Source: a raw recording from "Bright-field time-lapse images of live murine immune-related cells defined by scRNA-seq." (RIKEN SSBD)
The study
The depositors filmed single live mouse cells, then isolated each with an automated cell picker and profiled it by single-cell RNA sequencing, which assigned its type. One set covers three cell lines (T cell, leukemia, hematopoietic progenitor), apparently imaged as a mixture (inferred from the file name); another covers primary blood CD4+ T, CD8+ T and B cells.

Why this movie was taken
It is one of many recordings in a collection pairing live-cell images with sequencing-defined types. This cell was assigned to the hematopoietic progenitor line. No treatment, stimulus or control is recorded; medium, temperature and substrate are unknown. Imaging is greyscale bright field in one focal plane (Nikon Ti2-E, 20x); brightness is optical contrast and depends on focus, not a reporter. There are 30 frames, 1 min apart, from 0 to 29 min. The 32 x 32 µm crop was enlarged 4x (0.08 µm per pixel as shown) with fixed contrast and no averaging. It appears re-centred on the cell in each frame (inferred), so travel across the dish cannot be read.

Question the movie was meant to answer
What do the outline, size and bright-field texture of this cell look like over 29 min, and do they change?

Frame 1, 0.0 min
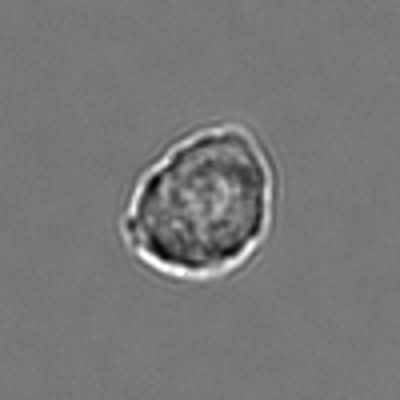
This is a single living mouse blood-forming cell, assigned by its later RNA profile to the hematopoietic progenitor line. Such cells normally grow in suspension or only loosely attached. An actin-myosin cortex beneath the plasma membrane holds them near-round against internal pressure, and local changes in cortical tension or actin assembly let them bulge, ruffle or crawl. Progenitors typically have a large nucleus in a modest rim of cytoplasm packed with ribosomes and mitochondria. The recording asks how far this cell's shape, size and internal texture vary over half an hour before it is picked for sequencing; no stimulus is recorded.

At the start the cell appears intact, with a continuous, sharply refracting edge. It is clearly elongated, about 13 µm long and 11 µm wide: it tapers to a blunt corner on one side, has a slightly flattened flank, and carries a small protrusion at the opposite end. That asymmetry suggests uneven cortical tension or protrusion, though whether the protrusion is a bleb, a ruffle or a rear remnant cannot be told from one frame. The mottled interior fits a cell full of organelles and chromatin, but without labels the nuclear boundary is uncertain. I see no division furrow or fragmentation.

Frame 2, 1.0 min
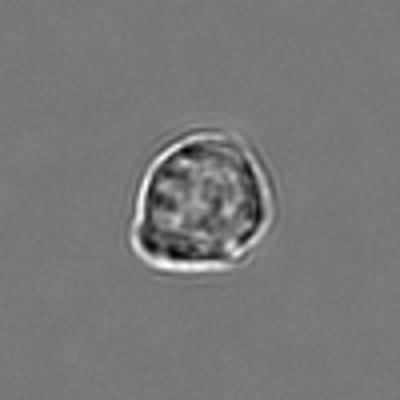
The cell remodels its surface within a single minute, so its cortex is active rather than holding a fixed shape. The blunt corner has rounded off and the flattened flank now bows outward. The small protrusion is no longer distinct; a broader lobe occupies that end, set off by a shallow notch, and the adjacent margin has straightened. At the other end of that straight margin, the edge is interrupted by a small fold or thin, faint bulge.

Local contraction by myosin in some places, with cortical weakening or new actin assembly in others, would probably redistribute cytoplasm this way. In other cells a full cycle of bleb growth and retraction takes roughly a minute (PMC4632591), so one-minute sampling cannot separate a bleb from a ruffle. The outline has shortened to about 12 by 11 µm and covers about a tenth less area, which could mean rounding up in height rather than lost volume. The internal mottling is also rearranged, through organelle movement, or because a loosely attached cell rolled or shifted in focus; rolling could explain part of the outline change too.

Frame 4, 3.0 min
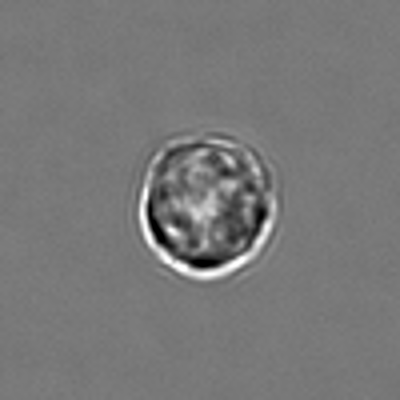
The cell has pulled its irregular surface back into a nearly round, slightly egg-shaped outline, so the lobe, notch and straight margin were short-lived deformations. It did not round steadily: at 2 min the lobe and notch had faded, but the outline was angular, with breaks in the refracting edge and a shallow bulge at the end opposite the former straight margin. By 3 min these had mostly smoothed out, leaving a small irregularity and a faint doubled contour on one flank, perhaps a residual fold or low bleb.

Probably actin reassembled beneath the bulging membrane and myosin evened out cortical tension, letting internal pressure restore the round form. In other cells blebs retract this way within a minute or two, though ruffles folding back or the cell rolling remain possible. The span stays about 11–12 µm, so there is no clear volume loss. The internal mottling has rearranged again, and the dark crescents under part of the edge may reflect a steeper surface or a focus change rather than gathered organelles.

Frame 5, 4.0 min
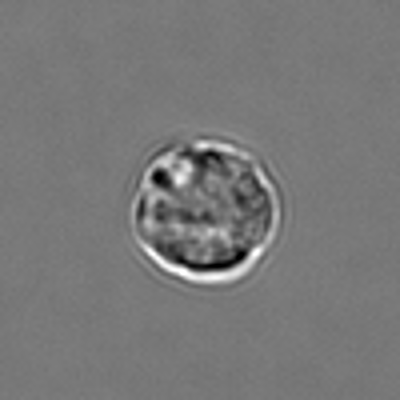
The cell does not stay rounded: its surface deforms again within a minute, so the near-round form at 3 min was a pause, not a settled state. It has widened across its former short axis and shortened slightly along the long one, making it about as wide as long at 11–12 µm, with no clear change in volume. Shallow corners now set off a broad cap at the strongly refracting end, while on the opposite shoulder the edge is interrupted beside a new, sharply contrasted dark and bright patch.

That patch is probably a membrane fold or small bleb seen partly from above, where the cortex has locally buckled or loosened; a vacuole or granule cluster brought into focus could look similar. The interior has also changed, from coarse patches to finer mottling with a dark streak. So wholesale a change in one minute makes rolling or a focus shift likely contributors, alongside cortical remodelling.

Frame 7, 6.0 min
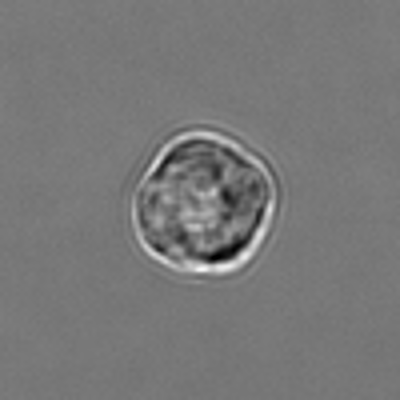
The cell seals its disturbed shoulder while shifting its bulges elsewhere, so the cortex keeps redistributing tension rather than settling into a sphere. At 5 min the contrasted patch had faded but stayed in place beside a small step in the edge; by 6 min it is gone and the margin there is continuous and nearly straight. Loss within two minutes favours a fold or small bleb being drawn back in, probably by renewed actin and myosin, though a vacuole leaving focus is still possible.

Meanwhile the broad cap narrowed to a blunt point at 5 min, then flattened, and the opposite end now forms a wide dome flanked by shallow indentations. The patch and the dark interior streak kept roughly their positions from 4 to 5 min, so that reshaping was probably true deformation rather than rolling. By 6 min the interior has rearranged and rolling cannot be excluded. The span stays near 11–12 µm, so there is no clear volume change.

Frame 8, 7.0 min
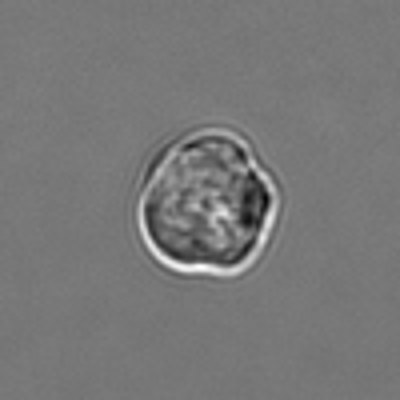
The cell tightens its surface locally instead of smoothing it out. One of the two shallow indentations flanking the dome has sharpened into a distinct notch, while the other has relaxed into a nearly straight flank. Beyond the notch, the neighbouring margin has drawn out into a blunt, angular shoulder, and the flattened end opposite the dome now dips slightly inward.

The notch deepened close to where an indentation already lay, which favours real deformation over the whole cell simply rolling. Myosin is probably pulling the cortex in there while pressure pushes cytoplasm into the shoulder, although a membrane fold coming into profile could look similar. The two inward dips are shallow and not directly opposed, so they give no good evidence of a division furrow.

The dark crescent at the indented end has faded, and a dark band now lies inside the shoulder. This could reflect displaced organelles, a steeper surface or a focus shift. The span remains about 11–12 µm, so there is no clear volume change.

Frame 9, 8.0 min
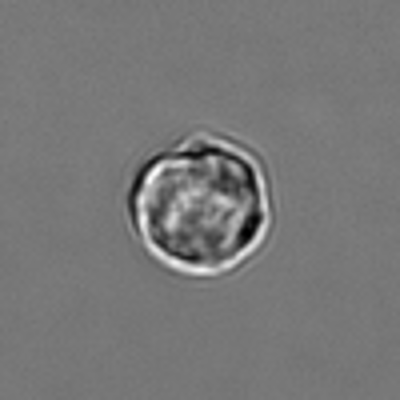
The cell rounds up its main body while still deforming its surface in patches. The notch and the inward dip opposite it have both been pushed out within a minute. Their loss weakens further any reading of a division furrow and fits cortical tension relaxing there so that internal pressure could restore the curve.

At the former dome end, a small, faint peak now rises above a dark line that continues the contour of the body. It is probably a low bleb, with membrane lifted off the cortex, or a thin ruffle. The dark band inside the old shoulder is now a compact patch beside a blunt corner, bounded inward by a nearly straight edge. That could be an organelle-poor pocket or another fold, if it is the same structure.

The opposite flank shows a stronger dark rim outside its bright edge, suggesting a tilted or overhanging surface there. With the coarser interior, this makes rolling or a focus shift plausible contributors. The span stays near 11 µm, so volume loss is not evident.

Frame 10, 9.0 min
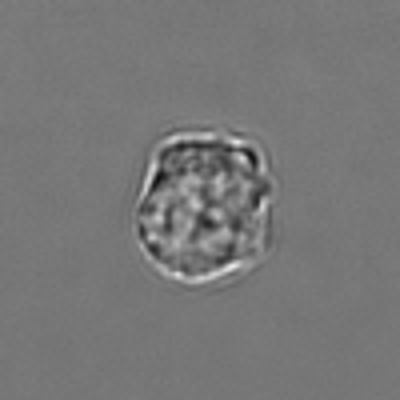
The cell breaks its rounded form again, and the deformation now involves much of its surface. The small peak has given way to a broad, flat-topped cap with two corners. Mottled cytoplasm now lies beneath its edge, and the neighbouring flank is straight. A low bleb may have widened and filled as cytoplasm flowed in, with the cortex tightening at its base, but a one-minute gap cannot show that sequence.

On the opposite flank, the refracting edge breaks at a small, dark-sided notch. Beyond it, a pale, weakly refracting margin replaces the compact dark patch and blunt corner. This is probably a thin ruffle or shallow bleb. The patch's disappearance within a minute favours a transient fold or pocket over a lasting organelle.

The strong outer rim has gone and the interior is more finely mottled, so rolling or refocusing probably contributes. The cell is now about 12 by 11 µm, without clear volume change.

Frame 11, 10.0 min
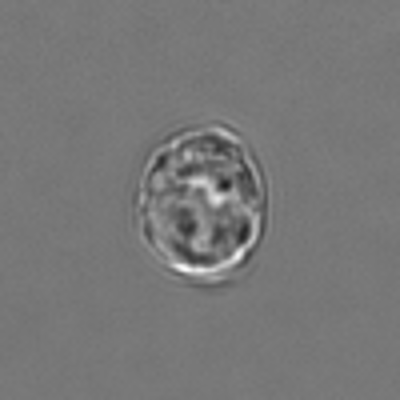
The cell draws its angular outline into a smooth oval, so the broad deformation at 9 min was again short-lived. The flat-topped cap is now a narrower, rounded dome, with only a shallow step on one shoulder and a faint corner on the other. The flank notch and pale margin are gone, and a continuous but doubled contour runs there, perhaps a flattened remnant of the ruffle or bleb lying against the body. Cortical actin and myosin probably pulled these bulges in and evened out tension.

The cell is now about 12 by 10 µm, slightly narrower than before. Cytoplasm may have shifted into height, so this is not evidence of volume loss.

Inside, fine mottling has given way to coarse patches and a bent, bright band beside a compact dark spot. This could be a surface fold seen from above, a vacuole or a granule cluster. With the doubled edges, so complete a change suggests that rolling or a focus shift contributed.

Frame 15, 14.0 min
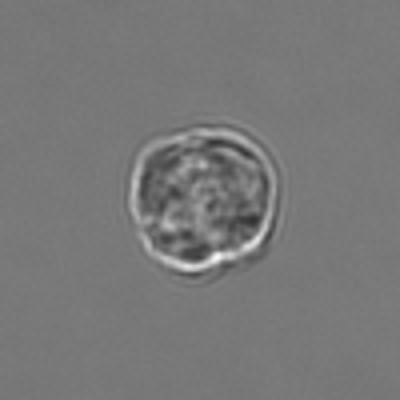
The cell keeps passing between rounding and local bulging, with no progressive spreading or polarity. By 11 min its body had drawn into a smooth egg, about 13 by 10 µm, although a thin outer layer still lay beyond the bright edge on one shoulder, probably a low bleb or flattened ruffle. The bright band and dark spot were gone, which makes a surface fold or focus effect likelier than a lasting vacuole. At 12 min one flank reached out as a faint, thin-edged corner, probably a ruffle or low bleb. By 13 min the corner had blunted and the body was a slanted oval, about 12 by 10 µm.

In the last minute the cell broadened to about 11.5 µm both ways. Its strongly refracting end is now pinched by a shallow notch, perhaps a local myosin contraction or fold. On the far shoulder, a dark crescent lies between the outer edge and an inner bright arc, consistent with membrane lifted over organelle-poor cytoplasm. No matching deep constriction suggests a furrow. The bright rim had faded over 10–13 min and returned just as the outline enlarged, so part of the gain is probably optical. Flattening or rolling could add to it, and swelling cannot be concluded.

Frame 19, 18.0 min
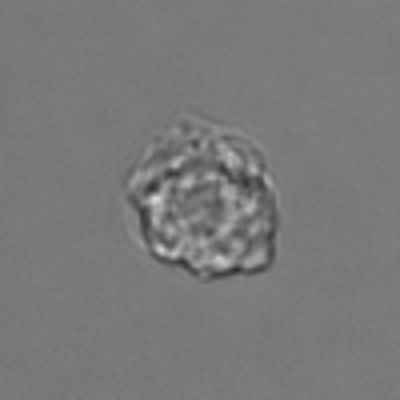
The cell now deforms its surface more extensively than at any earlier time, after another brief and partial rounding. At 15 min the notch had opened into a straight flank while the margin across from it crumpled into small folds; by 16 min these had smoothed into a rounded but angular outline. At 17 min a sharp notch returned near the strongly refracting end, again without an opposing constriction. At both 16 and 17 min a second contour ran inside the margin on part of the far side, so membrane there was already layered over the denser body.

The largest change comes in the last minute. A faint, uneven veil extends from that same side, beyond a dark arc bordering the denser body, lengthening the cell to about 13 µm, while the opposite margin becomes lobed. The veil is probably a thin, actin-driven ruffle or lamella, perhaps with several low blebs; its irregular edge fits one smooth bleb less well. A smoother central area might be the nucleus, but this is uncertain.

The bright rim had turned dark between 15 and 17 min, before the veil appeared, so a height or focus change was already under way. It may make thin membrane easier to see, though it would not by itself produce a lobed outline. Early injury is possible, but there is no clear fragmentation, and one frame cannot show lasting spreading or swelling.

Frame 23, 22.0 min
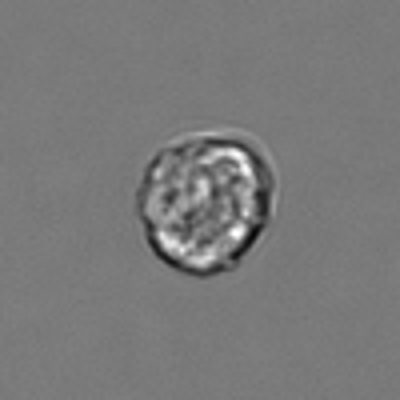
The cell draws in the veil and rebuilds a compact, near-round body, showing that the large deformation at 18 min was reversible. By 19 min the lobed margin opposite had smoothed, and the veil had gathered into a layered cap that stretched the cell to nearly 14 µm. At 20 min the cap had shrunk to a low, faint dome that continued as a thin fringe down one flank, about 1 µm beyond the dark edge of the body. By 21 min a continuous refracting edge had replaced both, with only a low hump where the dome had been, while the body broadened and tapered at the opposite end. The hump and taper were rounded away within the next minute, leaving a cell about 11 µm across with one tiny bump on its margin.

Retraction over two to three minutes, with folded layers, fits a collapsing ruffle or cluster of blebs, probably pulled in by myosin as cortical actin reassembled. Recovery makes the early injury raised at 18 min less likely. The smooth central area did not persist clearly, so it remains weak evidence for the nucleus. The rim is strongly dark by 22 min, so refocusing, or a change in the cell's height, probably contributes to its altered look.

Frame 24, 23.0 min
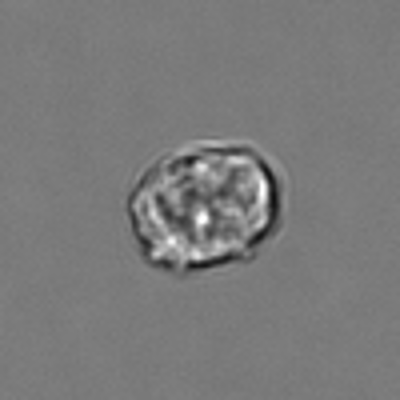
The cell leaves its near-round state within a minute, lengthening across one axis and narrowing across the other into a slanted oval of about 12 by 10 µm. The outline area is little changed, so this looks like redistributed cytoplasm, with no clear sign of swelling or shrinkage.

The tiny marginal bump seen at 22 min is probably still there, at a similar place on the edge and slightly more distinct. If it is the same structure, large-scale rolling is less likely to explain the elongation, and uneven cortical tension more likely. It could be a small bleb, a membrane tuft or an attached remnant.

Further along that margin, the dark rim is newly interrupted by a second small projection beside bright, crumpled texture. At the adjacent blunt end, a bright inner line runs roughly parallel to the edge. Together these suggest membrane folding, or a low bleb or ruffle layered over the denser body, probably where the cortex is locally contracting or detaching. The new bright central spot could be a granule, vacuole or surface fold. No paired constriction indicates division.

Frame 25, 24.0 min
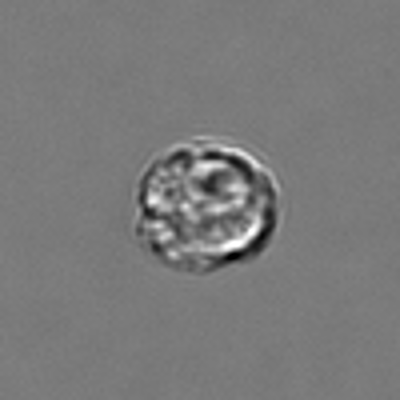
The cell pulls its slanted oval back toward a round form, about 11 µm across, but its surface stays folded and layered, so shape recovery and local buckling proceed together. The lone bump seen at 23 min is gone. Retraction of a small bleb or membrane tuft would explain this, but rolling could also have carried it out of view.

The crumpled surface remains disturbed: the dark rim is broken beside bright folds and a faint projection, probably where the cortex is still buckled or weakly attached. This may be the same projection that stood beside crumpled texture at 23 min. It now lies further round the margin, as would happen if the cell had turned in place, but fresh buckling nearby could look the same. On the opposite side, a thin margin lies outside a dark inner arc that ends at a new shallow notch, consistent with a low bleb or ruffle layered over the denser body.

Inside, a finely granular zone, probably organelle-rich cytoplasm, now adjoins a smoother oval area with a dark centre. That area could be the nucleus or a surface dimple. The central bright spot has faded, and so broad a change makes rolling or refocusing likely contributors.

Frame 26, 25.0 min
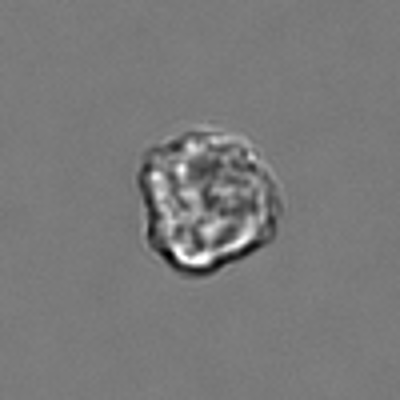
The cell gives up its rounded form within a minute and becomes angular, as tension around its cortex turns uneven again. The crumpled flank has repaired its broken contour: a continuous dark rim now runs along it, nearly straight and slightly drawn in. The folds or weakly attached membrane there were probably pulled back as actin and myosin reassembled, which argues against lasting damage.

Next to that flank the cell pushes out a blunt, strongly refracting lobe, separated by a shallow dip from a corner with a small, faint bulge. Local contraction beside the lobe probably displaced cytoplasm into it, and the faint bulge may be a low bleb. The thick dark inner arc and its notch are gone, but a thin outer margin persists along part of that side, perhaps the remnant of a ruffle.

The smooth oval with a dark centre has given way to coarse mottling, so a surface dimple or focus effect is now likelier than the nucleus. Rolling could contribute. The span stays at 11–12 µm, with no clear volume change or furrow.

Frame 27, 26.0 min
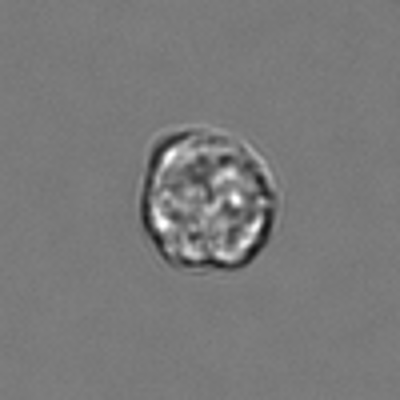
The cell rounds up again within a minute, pulling in most of its angular surface and leaving only shallow local dips. The straightened flank now bows outward under a continuous dark rim, and the corner with its faint bulge has gone. This fits a low bleb or ruffle being drawn back as cortical tension evens out, and it supports the view that the flank's crumpling was reversible. On the shoulder beyond the lost corner a thin outer line still runs outside the body, so layered membrane there has not fully settled.

The strongly refracting lobe has flattened into two broad curves meeting at a shallow notch, probably where myosin pulls the cortex in or the membrane folds. No matching constriction lies opposite, so a furrow remains unlikely. On the neighbouring flank, a bright spot newly interrupts the dark rim, perhaps a small fold or tiny bleb.

The span is 11–12 µm, with slightly less area than before, but gained height could explain that without volume loss. The rearranged mottling leaves rolling or refocusing as possible contributors.

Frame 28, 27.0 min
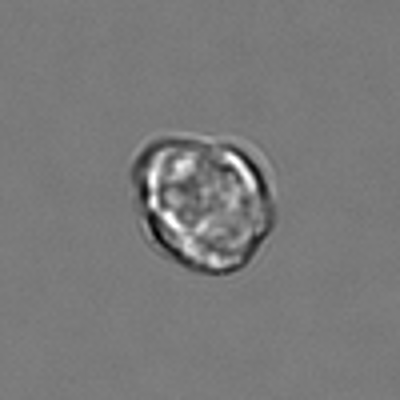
The cell leaves its brief rounded state again, lengthening into a slanted oval of about 12 by 10 µm while membrane lifts or folds at one end. The outline area is similar, so cytoplasm has probably been redistributed by uneven cortical tension, with no clear swelling or shrinkage. The notch between the two broad curves has been pushed out into a smooth margin, further evidence that it was a passing indentation.

At one blunt end, a faint outer layer now overhangs a bright inner arc, set off by a shallow break in the rim on one side and a kink on the other. This is probably a low bleb or ruffle over the denser body. The two dips are shallow and off-centre, so they do not suggest division. The bright spot in the rim is gone, and a small stepped corner now lies nearby, perhaps the same fold reshaped.

The central bright spot is lost and the mottling is finer, so rolling or refocusing may contribute.

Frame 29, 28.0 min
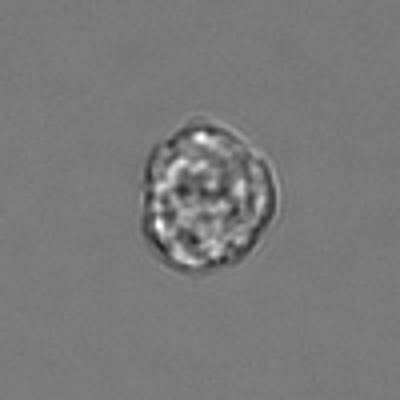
The cell again shifts where its surface bulges instead of rounding up. Its long axis now lies at an angle to the slanted oval of 27 min, at about 12 by 10.5 µm, so there is no clear volume change. The faint layer overhanging the blunt end is no longer distinct, and only a small step in the rim remains nearby. A low bleb or ruffle was probably drawn back within the minute.

A broad cap now rises between that step and a shallow notch on the other shoulder. Beyond the notch, a crescent of margin lies outside an inner dark line, probably a new low bleb or folded ruffle over the denser body. The dips bound local bulges and do not form a furrow.

The interior is coarsely speckled, with several dark spots and a short bright arc, and the rim is weaker and beaded in places. That could be organelles and surface folds, but the overall contrast change makes refocusing or rolling likely contributors, including to the new axis.

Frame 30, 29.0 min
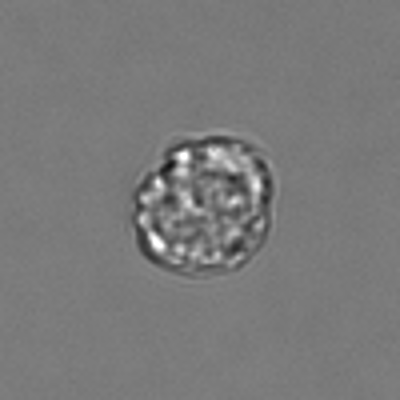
The cell ends the recording by pulling in its broad cap while its cortex buckles more sharply on one shoulder. It does not become rounder: it stays a slanted oval of about 12 by 10.5 µm, with its long axis turned again. The small step on that shoulder at 28 min has probably deepened into a notch, now marked by a dark wedge, with a blunt lobe on the flank beyond it. Myosin may be drawing in the cortex at the notch and pushing cytoplasm into the lobe, though a fold in profile is possible. The opposite shoulder's notch has smoothed out and its layered crescent is less distinct, as if a low bleb or ruffle were settling back. No matching constriction opposes the new notch.

The finer interior means rolling or refocusing may again contribute.

Over 29 min, outline and texture changed almost every minute, yet the cell kept returning to a compact body of 11–12 µm. Its projected area averages roughly 7% less in the last ten frames than in the first ten, but its rim turned from bright to dark over the same time, so this is not evidence of shrinkage. It showed no lasting spreading, stable polarity or division, which fits a loosely held cell with an active, self-repairing cortex.

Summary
In rounded blood cells generally, an actin-myosin cortex under the membrane resists internal pressure. Uneven tension, weak membrane attachment or new actin assembly lets the surface bulge or ruffle, and contraction draws it back. This progenitor-line cell probably works this way, though no molecule was labelled.

It began tapered, about 13 µm long and 11 µm wide, then rounded by 3 min. Local bulges and indentations came and went, including a notch at 7 min that was pushed out by 8 min and a flat-topped cap at 9 min that had narrowed to a dome by 10 min. The largest surface deformation was a thin, irregular veil at 18 min, on a side already layered at 16–17 min. It gathered into a layered cap, stretching the cell to nearly 14 µm at 19 min, and a compact body returned by 21–22 min. The surface buckled again from 23 min, with brief, partial rounding at 24 and 26 min. The last frame shows a compact, slanted oval with a newly sharpened shoulder notch. I saw no division, fragmentation or lasting polarity.

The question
The movie answers this partly. Outline is the clearest: the cell alternates between near-round (most exactly at 3, 4 and 8 min, less so at 22, 24 and 26 min), oval (10, 13, 23, 27, 29 min), and angular or lobed (7, 9, 25 min), with the largest change at 18–19 min. The body mostly spans 10–12 µm. Projected area averages roughly 7% less in the last ten frames than in the first ten, but the rim reverses contrast over the same time, and volume cannot be measured without height, so shrinkage cannot be claimed. Texture changes almost every minute; only from 4 to 5 min did the interior stay clearly recognisable. A slower change lies beneath this: the rim is bright over 0–9 min, weak over 10–13, briefly brighter at 14, and dark from 17 min to the end. A single focal plane cannot separate organelle movement from rolling or refocusing. One cell also cannot show what is typical of its type: in three other recordings assigned to this line, one cell stayed compact with brief bulges, while two kept a long process for much of the half hour.

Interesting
1. The cell's rim reverses from bright to dark during the movie and the interior becomes patchier. The reversal is clear and persists after 17 min, but its cause is not. Focus drift is the likeliest explanation: the cell's contrast was lowest around the reversal and recovered afterwards, and the cell-free background noise dipped at the same time, which points to a change in the whole image. Changed height, attachment or granularity remains possible. Three other cells of the line kept a mostly bright rim throughout, so the reversal is not a general feature of these cells. Z-stacks or quantitative phase imaging, with fixed beads as a focus reference, would test this.

2. The cell repeatedly rounds and deforms, perhaps through cycles of cortical weakening and contraction. I am fairly confident that shape fluctuates, but not that it is periodic. Since a bleb cycle in other cells takes about a minute (PMC4632591), one-minute frames may miss whole events. Imaging every few seconds with F-actin and myosin reporters, with and without myosin inhibition, would test it.

3. The cell made and withdrew a veil around 18–21 min, possibly a brief attempt to spread or probe its surroundings. Reversal is clear; a ruffle is only moderately likely over clustered blebs. It appeared just after the rim reversed, so thin membrane may also have been easier to see then. Membrane and F-actin labels, Arp2/3 inhibition, and adhesive versus non-adhesive substrates would distinguish these.

